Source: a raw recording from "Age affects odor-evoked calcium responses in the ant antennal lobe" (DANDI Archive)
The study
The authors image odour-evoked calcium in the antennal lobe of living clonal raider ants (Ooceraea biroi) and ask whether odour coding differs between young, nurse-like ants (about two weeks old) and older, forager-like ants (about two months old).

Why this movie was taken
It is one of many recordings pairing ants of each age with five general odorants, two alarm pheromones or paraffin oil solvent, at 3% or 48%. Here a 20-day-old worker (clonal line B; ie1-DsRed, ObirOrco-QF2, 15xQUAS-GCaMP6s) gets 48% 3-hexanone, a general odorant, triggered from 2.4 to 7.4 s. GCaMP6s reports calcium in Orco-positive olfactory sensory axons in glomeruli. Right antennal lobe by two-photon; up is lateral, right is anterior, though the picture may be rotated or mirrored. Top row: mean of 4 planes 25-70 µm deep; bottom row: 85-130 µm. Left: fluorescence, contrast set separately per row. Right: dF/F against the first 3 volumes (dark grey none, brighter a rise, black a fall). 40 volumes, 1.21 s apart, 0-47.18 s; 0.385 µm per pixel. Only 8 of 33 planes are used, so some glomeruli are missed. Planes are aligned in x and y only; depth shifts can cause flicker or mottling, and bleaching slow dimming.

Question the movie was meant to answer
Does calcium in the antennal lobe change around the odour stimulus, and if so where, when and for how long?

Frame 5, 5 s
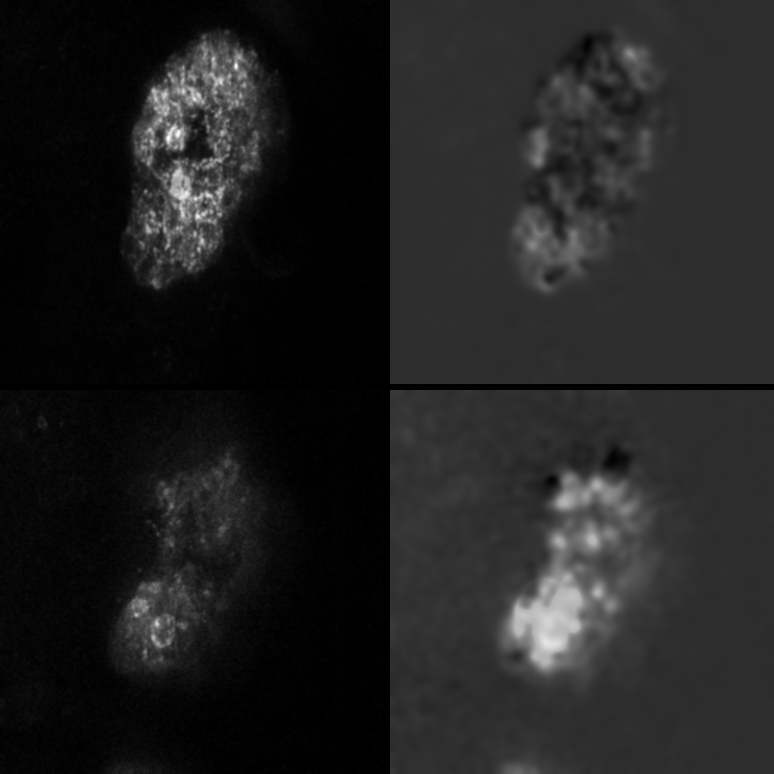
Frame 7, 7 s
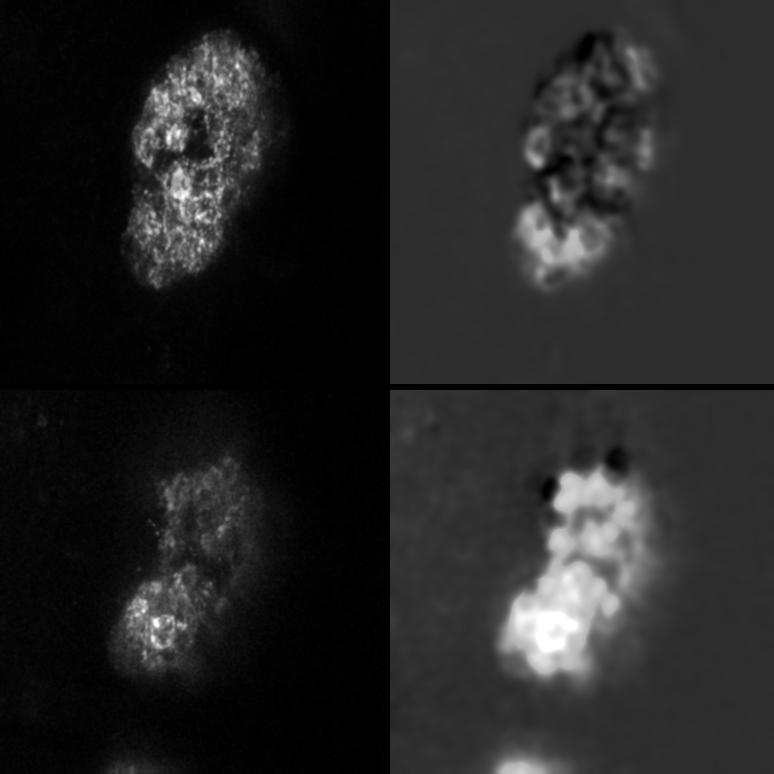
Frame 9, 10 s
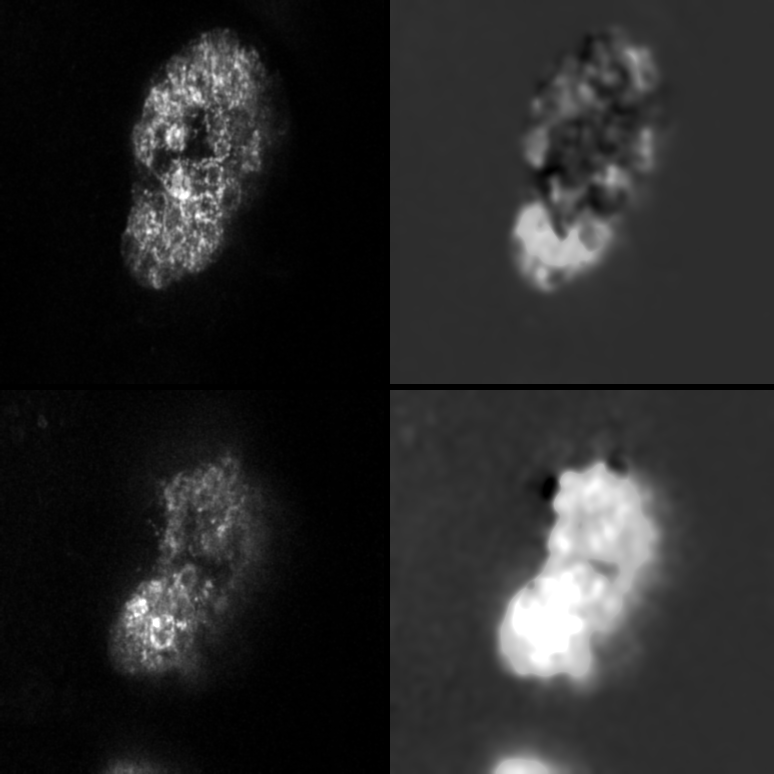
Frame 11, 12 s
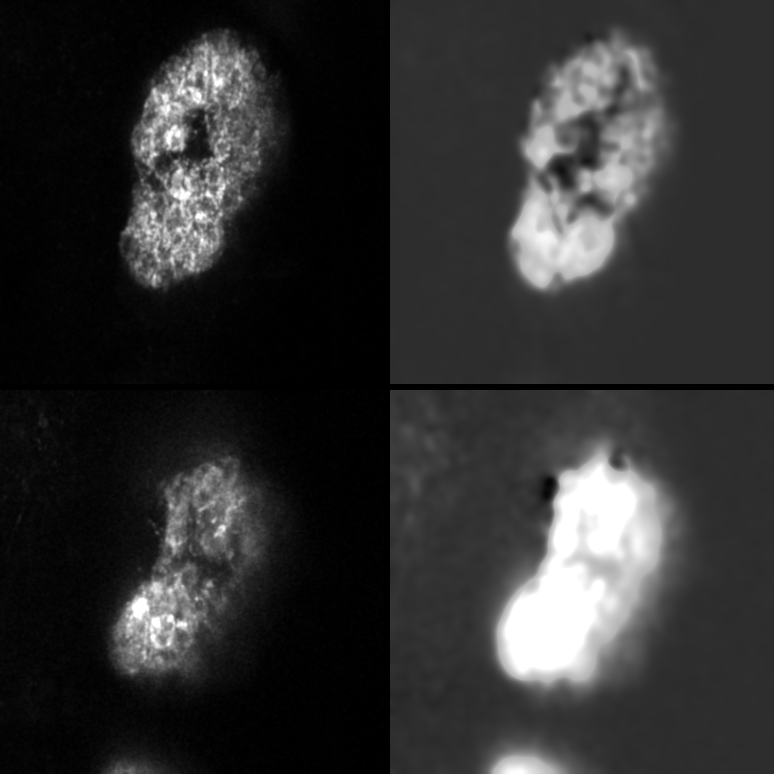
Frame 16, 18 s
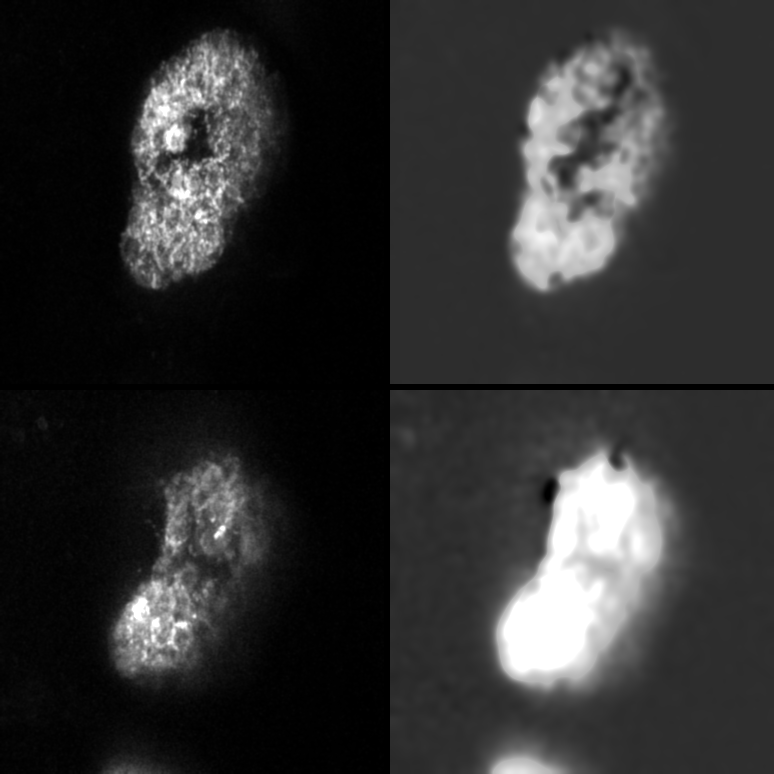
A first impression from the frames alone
Concentrated 3-hexanone drives an almost lobe-wide rise in sensory-axon calcium. Seen: discrete deep foci at 5 to 6 s fuse into a continuous sheet by 10 s, and most superficial terminals are above rest at 12 to 13 s. Established: earlier imaging in this species describes sparse glomerular responses to many odorants, and high concentration can recruit more glomeruli. Inference: either many Orco receptors respond to 48% 3-hexanone, or a few strong glomeruli are joined by a non-receptor-specific spread such as potassium build-up, synchronous depolarisation or a toxic vapour effect. Scattered light and display saturation exaggerate the breadth. The notes call the response broad but do not consider a non-receptor spread.

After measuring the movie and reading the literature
Strong 3-hexanone excites most of ant's antennal lobe
In all four trials examined, from three young clonal raider ants, a very strong puff of 3-hexanone raised calcium across almost all the deeper imaged part of the brain's smell centre, and in three of the four across most of the shallower part too, a broad response that the source paper already reports.

The tests that would settle the mechanism (3% against 48% 3-hexanone, solvent, Orco mutants, antennal recording, single-glomerulus traces) cannot be run here. What can be checked is the breadth of the response, and it holds.

Concentrated 3-hexanone raises calcium in the axon terminals of 45 of 46 deep and 53 of 56 superficial tiles in the main movie, after replacing a displaced first frame in the baseline. The deep mean reaches +382% and the superficial one about +87%. The superficial response is weaker: 30 of 56 tiles pass 50%. Over four trials of three young ants, 233 of 238 deep tiles respond. The superficial slab responds widely in three of four trials, but in only 12 of 51 tiles in the same ant's other trial. Ethanol at 48% in the same ant and 3% propionic acid in an old ant give no lobe-wide rise. Those comparisons exclude a general effect of strong vapour or valve switching, not an effect specific to 3-hexanone.

Could processing make this? Saturation is negligible, and subtracting the halo outside the lobe changes little. But each slab averages four planes 15 um apart with smoothing, so neighbouring glomeruli mix and the fraction responding is likely inflated. Discrete foci turning into a sheet is partly such an effect: 42 of 46 deep tiles are up at frame 5, and texture persists.

The main movie has one more feature: at 12.1 s, after the nominal odour end, 51 of 56 superficial and 42 of 46 deep tiles rise sharply in one interval. It is a sharp step in one of four trials only. A second ant accelerates mildly, the third rises in a single phase, and the same ant's other trial lacks it. Texture correlation to baseline fell just before the step, so a preparation change is not excluded, though both slabs rise and the rise lasts.

My preferred cause for the broad response is direct activation of many receptor types, which is inferred. The spread suggested by the first reader is possible but untested, and immediate deep recruitment does not favour it as the only cause.

The source paper already reports the central finding: very broad responses to 3-hexanone and isopropanol at high concentration in young but not old ants, citing Figure S3A. It names electrical coupling as an influence on odour coding, and its averaging of frames 9 to 14 would hide the time course. Carpenter-ant structure and modelling support coupling without a functional test. What remains is a single-trial late step with no known cause.

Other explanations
1. Non-receptor spread (potassium, coupled sensory neurons, network depolarisation). For: one near-simultaneous interval at 12.1 s in the main movie (51 of 56 superficial tiles), after the nominal odour end, missing in the same ant's other trial. Against: a sharp step occurs in 1 of 4 trials; other2 rises gradually (median superficial increments 0.06, 0.07, 0.09, 0.16, 0.09 at frames 9-13) and other3 in one fast phase; deep tiles are up at once; no travelling front resolved at 1.21 s. Sole cause about 8%; contributor about 25%.
2. Toxic vapour. For: high dose, slow decay. Against: signals return most of the way to baseline; ethanol does not do it. About 5%.
3. Delivery variation. For: the same ant's two trials peak at +382% and +156% deep, +87% and +14% superficial; the paper gives a 3 s delay and 5 s stimulus, so timing at the antenna is uncertain. Can explain trial differences and the late step, not the odour difference by itself.
4. Scatter or mixing. Ring subtraction tests the halo outside the lobe, but not mixing between adjacent glomeruli within it. About 5% as the main cause; some inflation of the fraction is likely.
5. Depth motion or laser. Texture correlation to baseline drops from 0.84 to 0.75 at frame 10, just before the step, and synchronous dips occur in other6 and ethanol movies. Against: consecutive correlation is 0.93-0.95 at the step, both slabs rise, the change is larger and lasts, far background moves about 1 raw unit. Under 5% for the broad response, perhaps 10% for the step.

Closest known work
PMC11265976 (opened) is nearest: same dataset, odour, dose and age, and it reports the broad response. Left as new: only the time course, with a late step in 1 of 4 trials and a superficial response that fails in one trial of the same ant; even that may be visible in figures I could not see.
PMC10317235 (opened): honeybee; glomeruli recruited rise with concentration and GABA limits this; projection neurons, not sensory axons.
PMC6157317 (opened): carpenter ant; structure and a model for gap-junction coupling of >100 neurons in a sensillum; function not tested.
PMC2841603 (opened): Camponotus fellah projection neurons; aliphatic odours evoke particular glomerular clusters.
PMC8668107 (abstract only): model of non-synaptic interactions in flies.
PMC13733831 (abstract only): same species and indicator; synchronous spontaneous events in pupae, not odour-evoked.
PMC10334690 (tried, not available).

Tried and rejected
Display compression, saturation, halo scatter, lateral motion, a displaced baseline frame and a response-dependent mask were tested and do not remove the broad response. Half-rise maps found no resolvable travelling front. My first reading that the late step repeats in other2 was withdrawn: its excess over neighbouring intervals is 0.07 superficial and 0.10 deep, against 0.23 and 0.34 in the main movie. The bottom-edge structure rises in all four 3-hexanone trials but is cut off, unidentified, and only 520 px in the main movie, so it decides nothing. Searches for potassium spread, spreading depolarisation and late responses found no matching insect result. Not possible here: 33-plane registration, neuropil subtraction per glomerulus, 3% against 48%, solvent, Orco mutants, antennal recording.

